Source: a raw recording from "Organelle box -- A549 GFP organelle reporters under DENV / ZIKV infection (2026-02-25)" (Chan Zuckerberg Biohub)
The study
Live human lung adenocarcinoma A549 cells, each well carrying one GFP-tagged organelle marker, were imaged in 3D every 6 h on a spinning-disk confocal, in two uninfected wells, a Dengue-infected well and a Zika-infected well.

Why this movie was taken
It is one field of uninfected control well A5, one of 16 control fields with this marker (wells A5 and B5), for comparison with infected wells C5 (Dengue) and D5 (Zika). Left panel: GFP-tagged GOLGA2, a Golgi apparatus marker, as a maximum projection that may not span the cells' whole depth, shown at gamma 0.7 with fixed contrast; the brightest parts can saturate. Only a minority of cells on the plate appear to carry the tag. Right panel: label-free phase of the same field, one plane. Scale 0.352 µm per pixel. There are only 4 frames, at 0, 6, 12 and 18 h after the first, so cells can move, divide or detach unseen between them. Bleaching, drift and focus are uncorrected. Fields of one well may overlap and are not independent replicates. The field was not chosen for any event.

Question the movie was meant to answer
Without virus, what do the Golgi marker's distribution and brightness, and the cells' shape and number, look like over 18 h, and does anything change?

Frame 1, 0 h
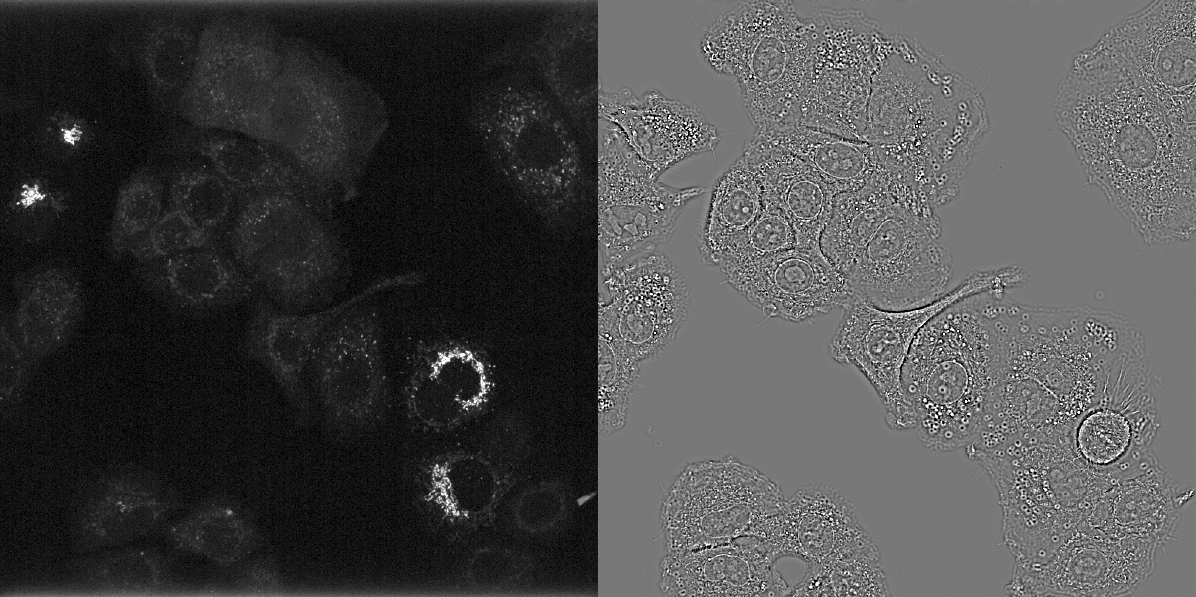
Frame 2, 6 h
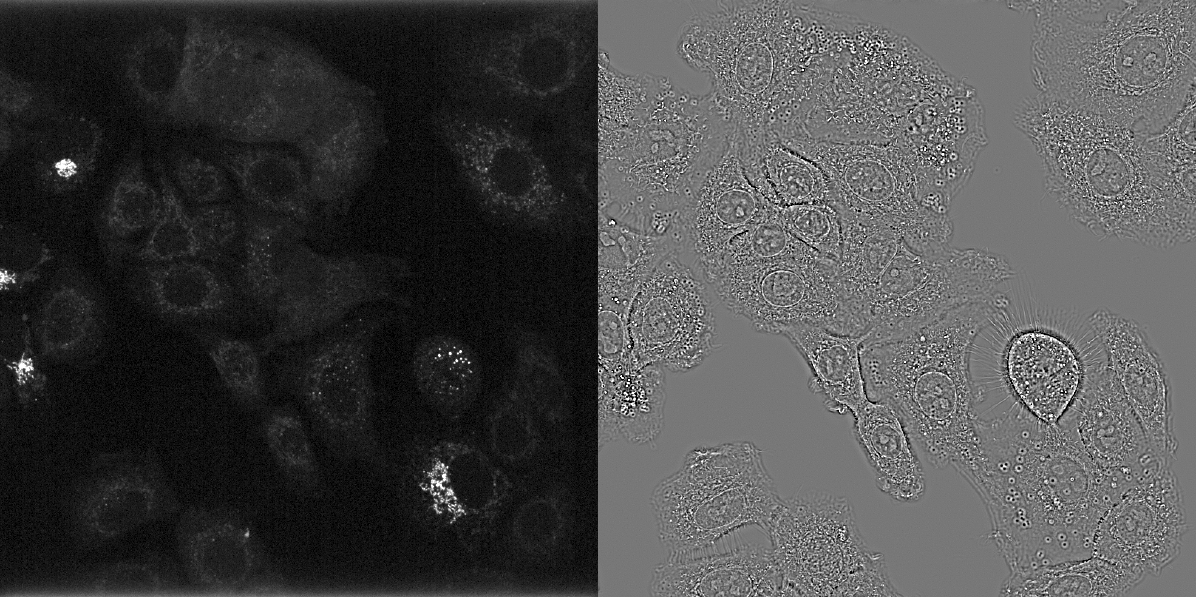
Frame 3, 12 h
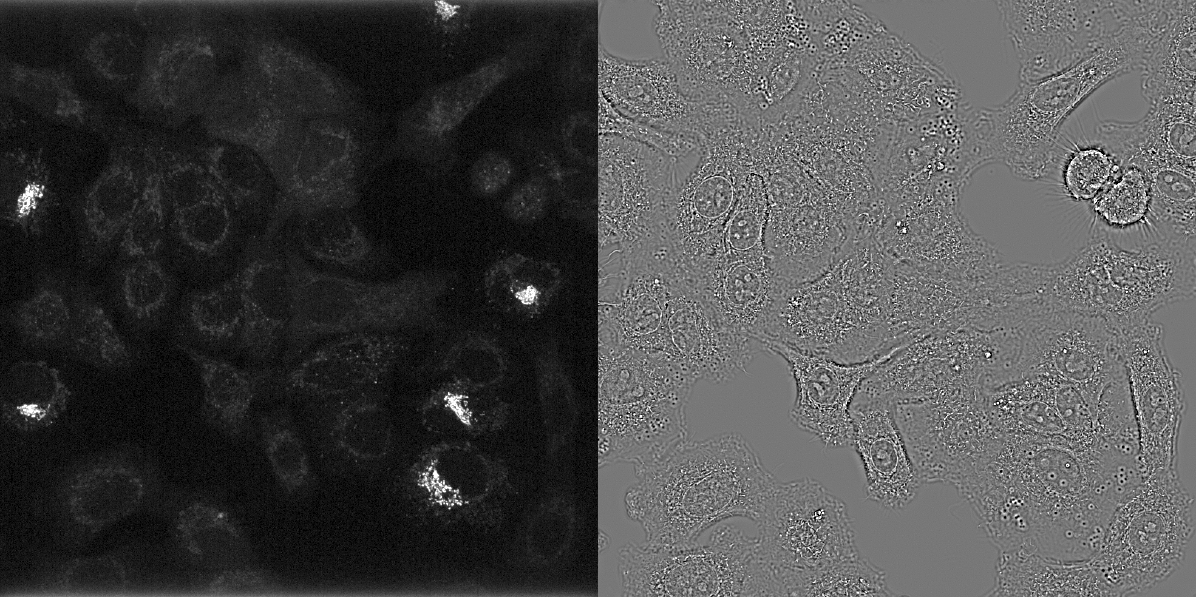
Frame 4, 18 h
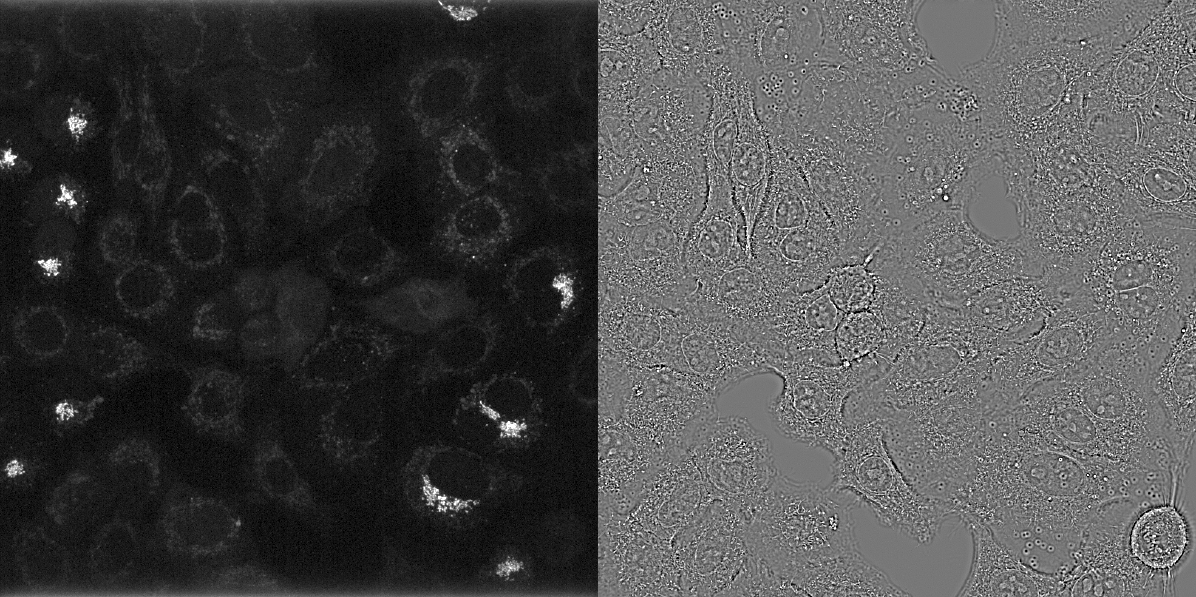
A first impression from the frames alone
A binucleate cell scatters its Golgi, and two cells with paired nuclei and one Golgi each follow. Seen: at 0 h the GOLGA2 arc surrounds one of two touching nuclei. At 6 h the cell is an unusually large rounded cell with separate GOLGA2 dots. At 12 and 18 h two spread tagged cells lie nearby, each apparently with two nuclei and one dense Golgi between or along them. Established: mitosis breaks the Golgi ribbon apart, and binucleate cells with extra centrosomes can divide on multipolar spindles. Inference: a multipolar division with incomplete cytokinesis passed on binuclearity. One shared Golgi per nuclear pair would suggest that the centrosomes cluster and set Golgi number. A failed division plus a tagged newcomer also fits.

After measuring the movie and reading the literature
A two-nucleus cell may make two-nucleus daughters
In one event, an uninfected lung-cancer cell with two nuclei rounded up with its Golgi scattered, and 6 h later two Golgi-tagged cells, which by 18 h each clearly showed two nuclei and one Golgi mass, stood nearby; they are probably its daughters, but the division itself was not seen.

What cannot be tested comes first: no frame shows a spindle, chromosomes or a furrow, no membrane marker shows whether each nuclear pair shares a cytoplasm, and centrosomes were not imaged. This is one event in one of six movies viewed; 0 of the 5 others showed another.

At the start, one Golgi-tagged cell holds two nuclei pressed together, with a bright Golgi arc around one. Six hours later a rounded, teardrop-shaped cell with retraction fibres sits there, its Golgi reduced to dots, as in mitosis (established). It covers about 575 µm², roughly twice two other rounded cells here, though another large rounded cell of unknown origin exists in well B5.

At 12 and 18 h two tagged cells lie nearby. A third, just below, is present in every frame and is not a product. The upper one stands where the ground was bare at 6 h. Two nuclei are clear in both by 18 h, but in only the lower one at 12 h.

The evidence for descent is place, timing and rarity of the tag. Their Golgi signals add up to 538 and 501, against 538 in the parent, but 5 of 14 other tagged cell-frames would have matched as well at 12 h, so this adds little. The upper cell's nuclei are also smaller than the lower's.

The evidence for shared cytoplasm is suggestive. GFP between the nuclei is lower than around them in the parent and the upper daughter, which 4 of 5 separate neighbour pairs do not show; but one does, a B5 binucleate cell shows it in only one of two frames, and the lower daughter is untestable. The phase line in the upper pair spans only the nuclear contact, as in that B5 cell.

The best reading remains a binucleate cell dividing into two binucleate daughters (about 0.55). A tagged newcomer (0.2) and four tightly paired daughters (0.15) stand. Maximum projection and 6 h gaps could have hidden a membrane or suggested a false lineage.

The first reader saw correctly. The proposed centrosome control of Golgi number is untested, and the B5 cell's Golgi varies between one arc and two patches.

The record has no paper. Binucleate daughters from incompletely cut multipolar divisions of binucleate cells are known from live imaging in PMC7250578, with related routes in PMC5355243. What is left as new is a spontaneous A549 case with the Golgi visible. Imaging every 5-10 min with chromatin, membrane and centrosome markers would decide it.

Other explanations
1) Failed or partial division plus a tagged binucleate newcomer. For: 6 h gaps; tagged cells enter at the edges; the upper cell is about 42 µm from the site; its nuclei are smaller than the lower cell's at 18 h; the signal sum would be matched by 5 of 14 other tagged cell-frames. Against: the newcomer must be both tagged and binucleate, and no tagged cell other than the persistent neighbour is close at 6 h. About 0.2.
2) Four mononucleate daughters in two tight pairs. For: the Golgi lies between the lower pair's nuclei, and the rim test has one false pass in five and one miss in two. Against: one Golgi mass per pair; the phase line in the upper pair spans only the nuclear contact, as in the stable B5 binucleate cell. About 0.15.
3) A lobed or refragmented nucleus after bipolar division. Against: separate outlines and nucleoli in each. About 0.05.
4) Artefact of projection or sampling. A maximum projection can lay cells at different heights over one another, hide an upright membrane and lose signal from a tall rounded cell; 6 h sampling can create a false lineage. Against its making the whole event: nuclear pairs are also seen in the single phase plane. It could account for the low 6 h signal and for part of the apparent sharing of Golgi. About 0.05.
5) The persistent lower tagged cell mistaken for a daughter: excluded.

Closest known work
Nearest: PMC7250578 (opened, passages): newly formed binucleate tetraploid DLD-1 and RPE-1 p53-/- cells filmed live; tripolar or tetrapolar anaphases often left two or more poles' DNA in one daughter, 'giving rise to binucleated or, rarely, trinucleated daughter cells'. Same: binucleate parent, binucleate daughters. Differs: drug-induced, other lines; a find for 'Golgi' returned nothing. Left as new: only a spontaneous A549 case with the Golgi visible.
PMC5355243 (opened, passages): in asbestos-treated HBEC and MeT5A cells, binucleate cells arise from failed cytokinesis of binucleate cells and from incomplete multipolar mitoses; no Golgi in the passages read.
PMC4891019 (passages): binucleate lung cancer cells (LC-HK2) enter multipolar mitosis; in a multinucleate cell four daughters fused again.
PMC3208627 and PMC6721694, passages: bipolar or multipolar fates of tetraploid cells.
PMC10941482 (passages): blocking Golgi unlinking causes binucleation; fixed cells, reverse causal direction.
PMC9263219 (passages): review of Golgi dispersal and partitioning in mitosis.
Gisselsson 2010 (PNAS), cited in PMC7250578, not opened.

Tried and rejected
Automatic sizing of rounded cells found none, not even the plainly visible ones, so it counts for nothing; sizes are by hand. Whole-frame phase correlation gave no usable drift. Golgi signal conservation, first taken as good evidence, was checked by hand against 14 other tagged cell-frames of a check and downgraded (5 of 14 match at 12 h). Rim test: unusable in 1 of 2 daughters, false pass in 1 of 5 separate pairs, miss in 1 of 2 positive-control frames. Nuclear areas did not settle ploidy: they sum to about 406 µm² in the parent and 585 µm² in the four nuclei at 18 h, and differ between the two cells. The idea that a daughter is the persistent tagged neighbour was rejected.

